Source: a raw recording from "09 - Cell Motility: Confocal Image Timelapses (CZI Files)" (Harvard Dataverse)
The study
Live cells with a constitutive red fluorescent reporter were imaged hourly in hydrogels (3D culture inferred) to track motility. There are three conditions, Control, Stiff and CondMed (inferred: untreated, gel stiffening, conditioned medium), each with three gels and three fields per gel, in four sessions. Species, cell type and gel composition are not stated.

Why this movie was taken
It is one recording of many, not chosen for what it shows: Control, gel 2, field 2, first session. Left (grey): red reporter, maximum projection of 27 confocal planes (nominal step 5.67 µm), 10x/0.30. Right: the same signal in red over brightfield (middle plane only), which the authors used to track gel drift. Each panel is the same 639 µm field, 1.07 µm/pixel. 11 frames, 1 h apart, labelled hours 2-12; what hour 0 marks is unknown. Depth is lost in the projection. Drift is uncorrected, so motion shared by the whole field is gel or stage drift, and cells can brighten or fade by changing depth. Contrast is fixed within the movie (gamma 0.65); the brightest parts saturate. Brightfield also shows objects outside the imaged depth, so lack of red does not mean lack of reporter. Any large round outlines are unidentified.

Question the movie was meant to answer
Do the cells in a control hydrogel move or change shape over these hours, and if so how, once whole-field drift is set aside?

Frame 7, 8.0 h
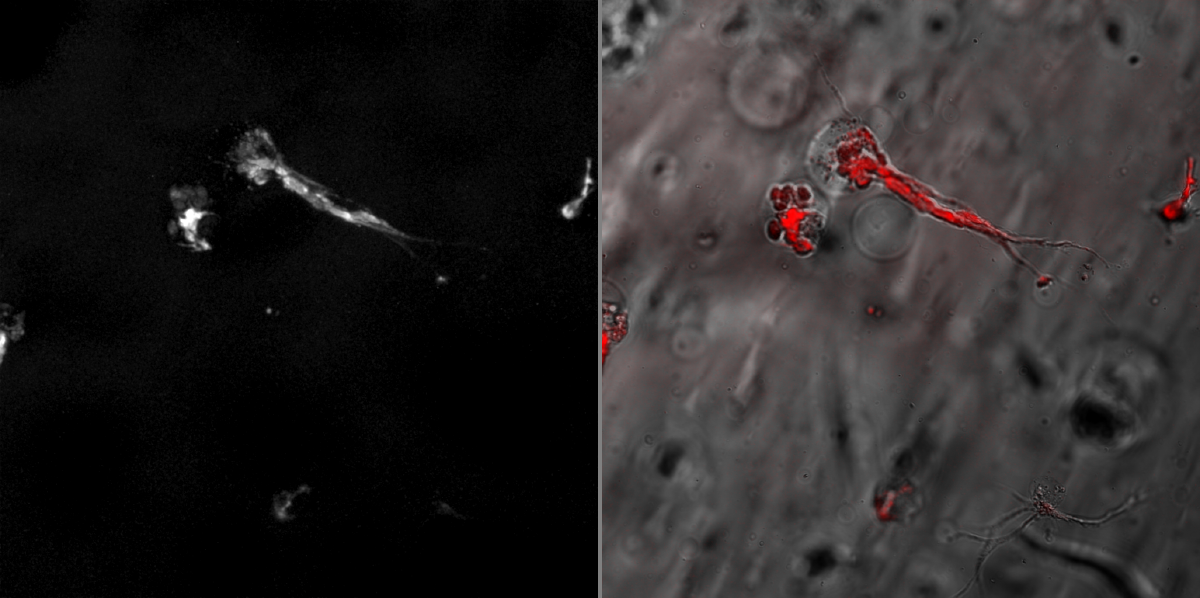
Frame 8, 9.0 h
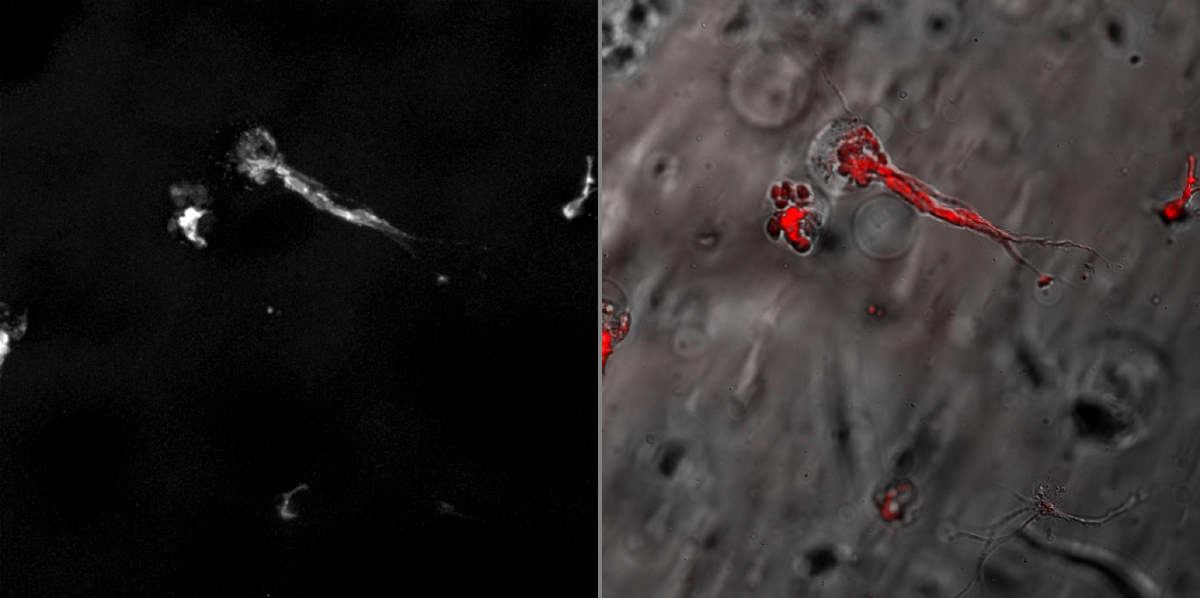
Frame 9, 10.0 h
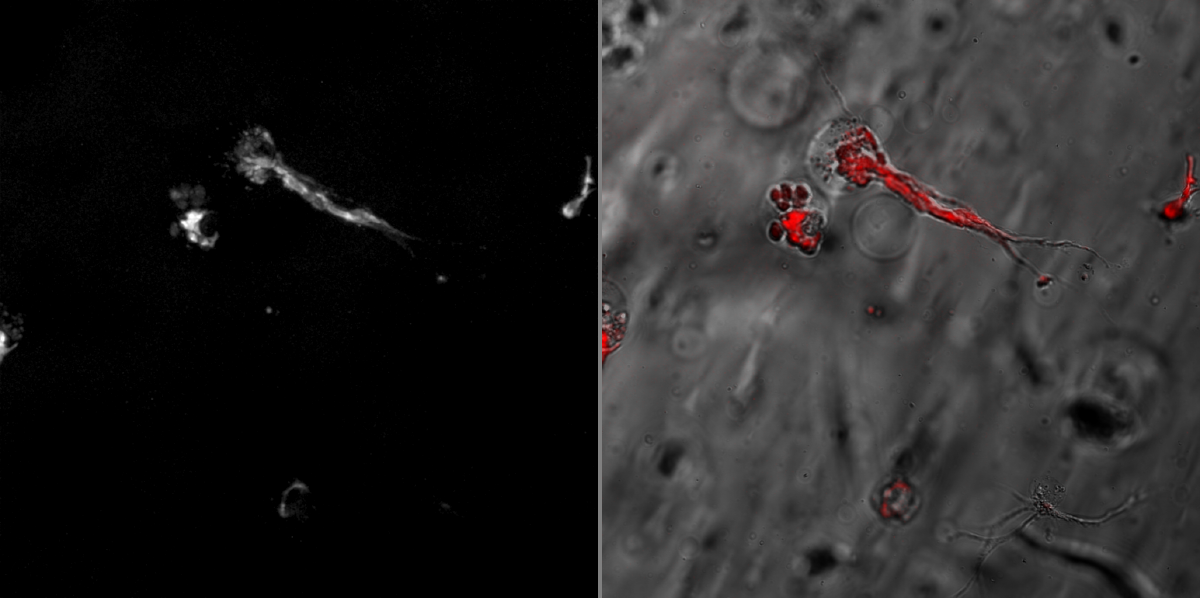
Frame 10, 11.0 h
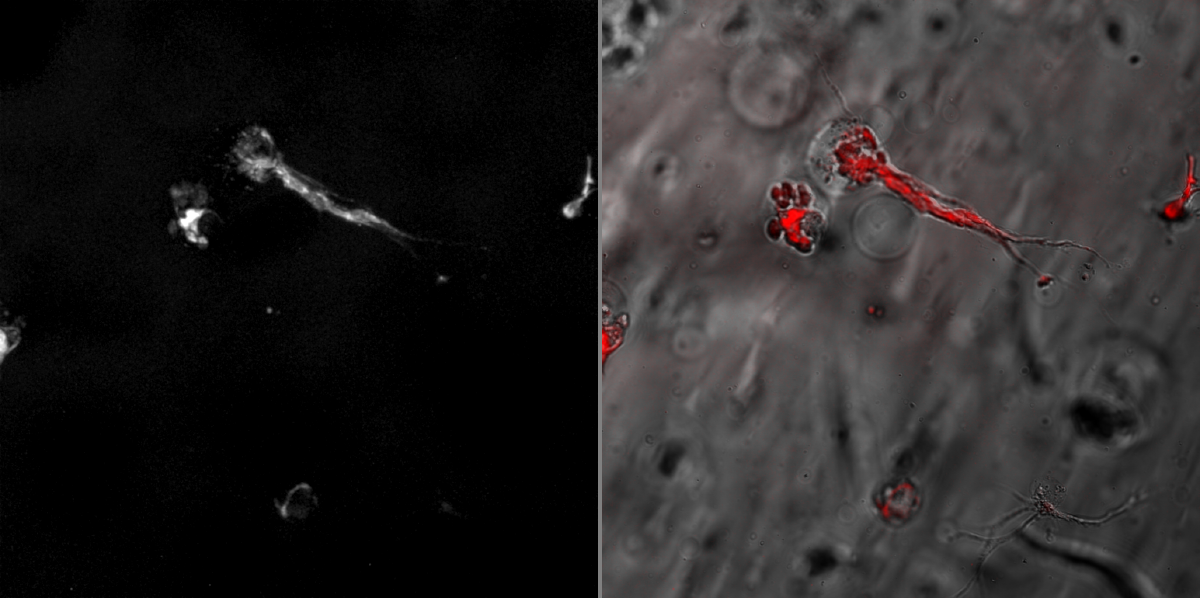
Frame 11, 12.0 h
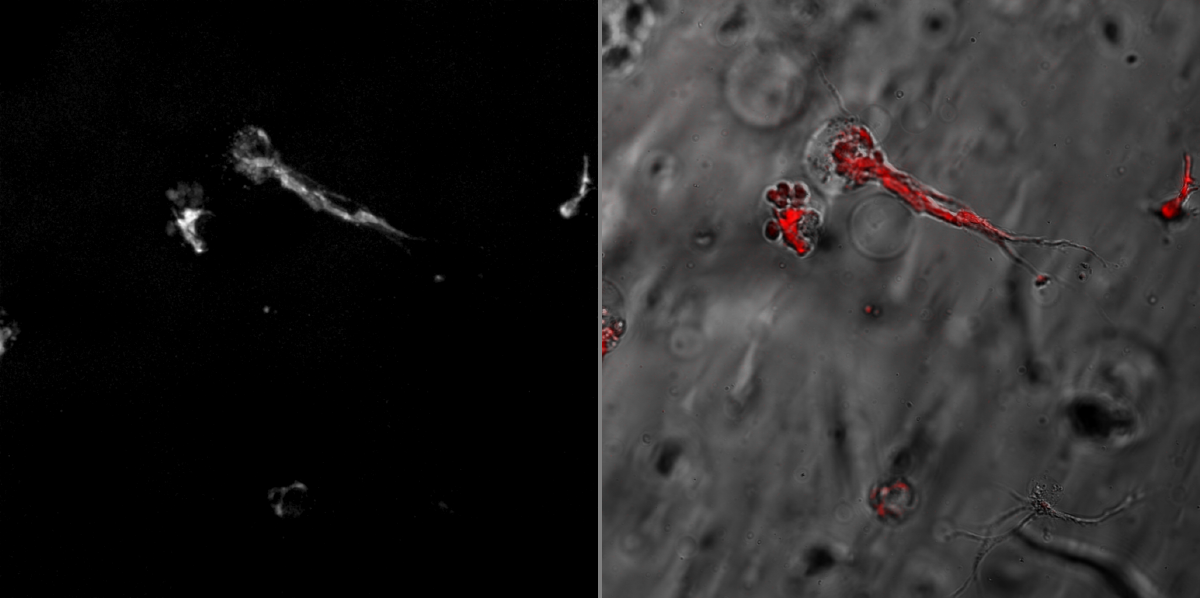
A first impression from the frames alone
The dim body's reporter reorganises from a granular or hooked strand into an open arc and then a near-complete rim. Seen: the reporter is a slender hook at 9 h, a C-shaped arc at 10 h and a more complete rim at 11 h, which becomes patchier at 12 h. The body becomes rounder in brightfield over the same interval. Inference: cytoplasm is redistributed around a reporter-poor interior. This could be vacuole growth, spreading over a sphere, engulfment of an unlabelled cell or particle, or swelling during death. Ring formation over about two hours is an ordered change that inert debris would not readily explain.

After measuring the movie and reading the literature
Round body's red label changes into open arc
In one dim round body in a control gel, the red label changed over about two hours from a bent strand into an open arc around a poorly labelled interior, but the flattened images cannot say whether its contents rearranged or the body turned over.

The main tests of meaning could not be run: there is no z-stack here, and no membrane, nuclear or viability label. What can be said concerns one body in one movie; I saw the same event in none of five others, which were sampled by eye.

In that body the red reporter is a hook at 9 h, a C-shaped arc at 10 h, a longer arc with faint interior signal at 11 h, and a branched pattern at 12 h. Rim coverage peaks at 11 h, at 0.83 or 0.94 depending on threshold. The 12 h fit sits on a different small loop, so it is not the same ring. An enclosed-hole test found no closed rim in 11 of 11 frames, though it is conservative. Nor is the sequence simple: a strand and small loop already exist by 5-8 h. Increased roundness could not be measured.

Shared drift or focus is unlikely. The body's brightfield correlation is 0.61-0.69 between 7 and 10 h, while five static objects stay at 0.95 or above. That test has limits: a sphere in another movie once fell to 0.69. The clearest non-rigid step is 9 to 10 h, where the best in-plane fit is 0.81. The next two steps fit modest rigid motion at 0.89-0.90, which counts against continued reorganisation. Absolute signal falls 25% from 9 to 10 h, though the ratio to the elongated cell rises, so conservation is unproven.

The maximum projection could itself have made an arc from a strand if a curved sheet turned out of the image plane. A cell elsewhere moves within a round outline, and another cell's hollow appears abruptly, perhaps from a depth change. My best guess, at about 45%, is thin labelled material following the interface with reporter-poor compartments, because the strand borders the faint sphere before and after. One rounded cell in conditioned medium shows a looser likeness, a rim round two dark compartments. A vacuole, an unlabelled neighbour, engulfment and degeneration remain unseparated.

The record does not mention this, and no source paper was found. The nearest known work I opened is giant-vacuole formation in detached, actin-disrupted cells (PMC11542918); methuosis (PMC3118192) and entosis (PMC10907354) give other familiar routes. What is left as new is one unexplained example in a control gel, so interest is low. Opening the CZI stack at 9-11 h would show a shell, a flat strip or a turned strand.

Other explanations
1) Out-of-plane turning of a curved sheet or clump, about 30%. FOR: an arc seen edge-on looks like a strand; the upper-right end stays within 3 px over 9-12 h, as turning about a line through it would allow; later steps fit near-rigid motion; a rounded cell in other5 moves inside a round outline. AGAINST: new branches at 12 h. The lower-left end moves by up to 8 px in x and 14 px in y, but may be a branch tip, so it does not decide.
2) Swelling, degeneration or death, about 12%. FOR: dim, granular, rounded; absolute signal dips. AGAINST: ratio to the elongated cell rises. Viability untested.
3) Local depth change altering what enters the projection, about 8%, including noise or drift. FOR: in other3 a hollow appears abruptly between 4 and 5 h, perhaps by a depth or field change. AGAINST: static neighbours here stay at 0.95-1.00; the nominal stack is about 150 um deep.
4) Engulfment of a cell or particle, about 5%. FOR: arc follows a sphere. AGAINST: the sphere is already beside the strand, no entry is seen, no closed rim.

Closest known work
Nearest: PMC11542918 (opened by keyword passages). Matrix-detached epithelial cells with disrupted actin; vacuoles arise at about 2 h and fuse into one giant vacuole. Same: hour-scale appearance of a large reporter-poor space in a rounded cell. Differs: drug needed, membrane label, known cell type, vacuole proven; here untreated control, unknown cell, open arc. Left as new: only an unlabelled, single-body example in a control gel, with cause unknown.
PMC3118192 (opened by keyword passages): drug-induced methuosis; macropinosomes fuse into large vacuoles within hours. Differs: drug, monolayer, death.
PMC10907354 (opened by keyword passages): entosis review; inner cell in a large vacuole, crescent outer nucleus. Differs: internalisation is established there; the arc here is reporter, not a nucleus.
PMC5342458 (not opened; abstract only): vacuolization in death and survival.

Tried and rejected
Whole-field drift or focus: made unlikely by static neighbours. In-plane rotation: not enough for 9->10 h, but near-rigid motion fits 10->12 h fairly well. Closed ring: not found by the hole test. Brightfield outline: three failures (a check tiny fragments then crash; a check pinned near its limit; a check merged objects), not used. Skeleton chord and sagitta: branch-dependent, only end positions noted. Intensity: a check and a check masks show a 9->10 h dip, so my earlier wording of no reporter loss is withdrawn. Fixed-circle coverage and depth: not tested.

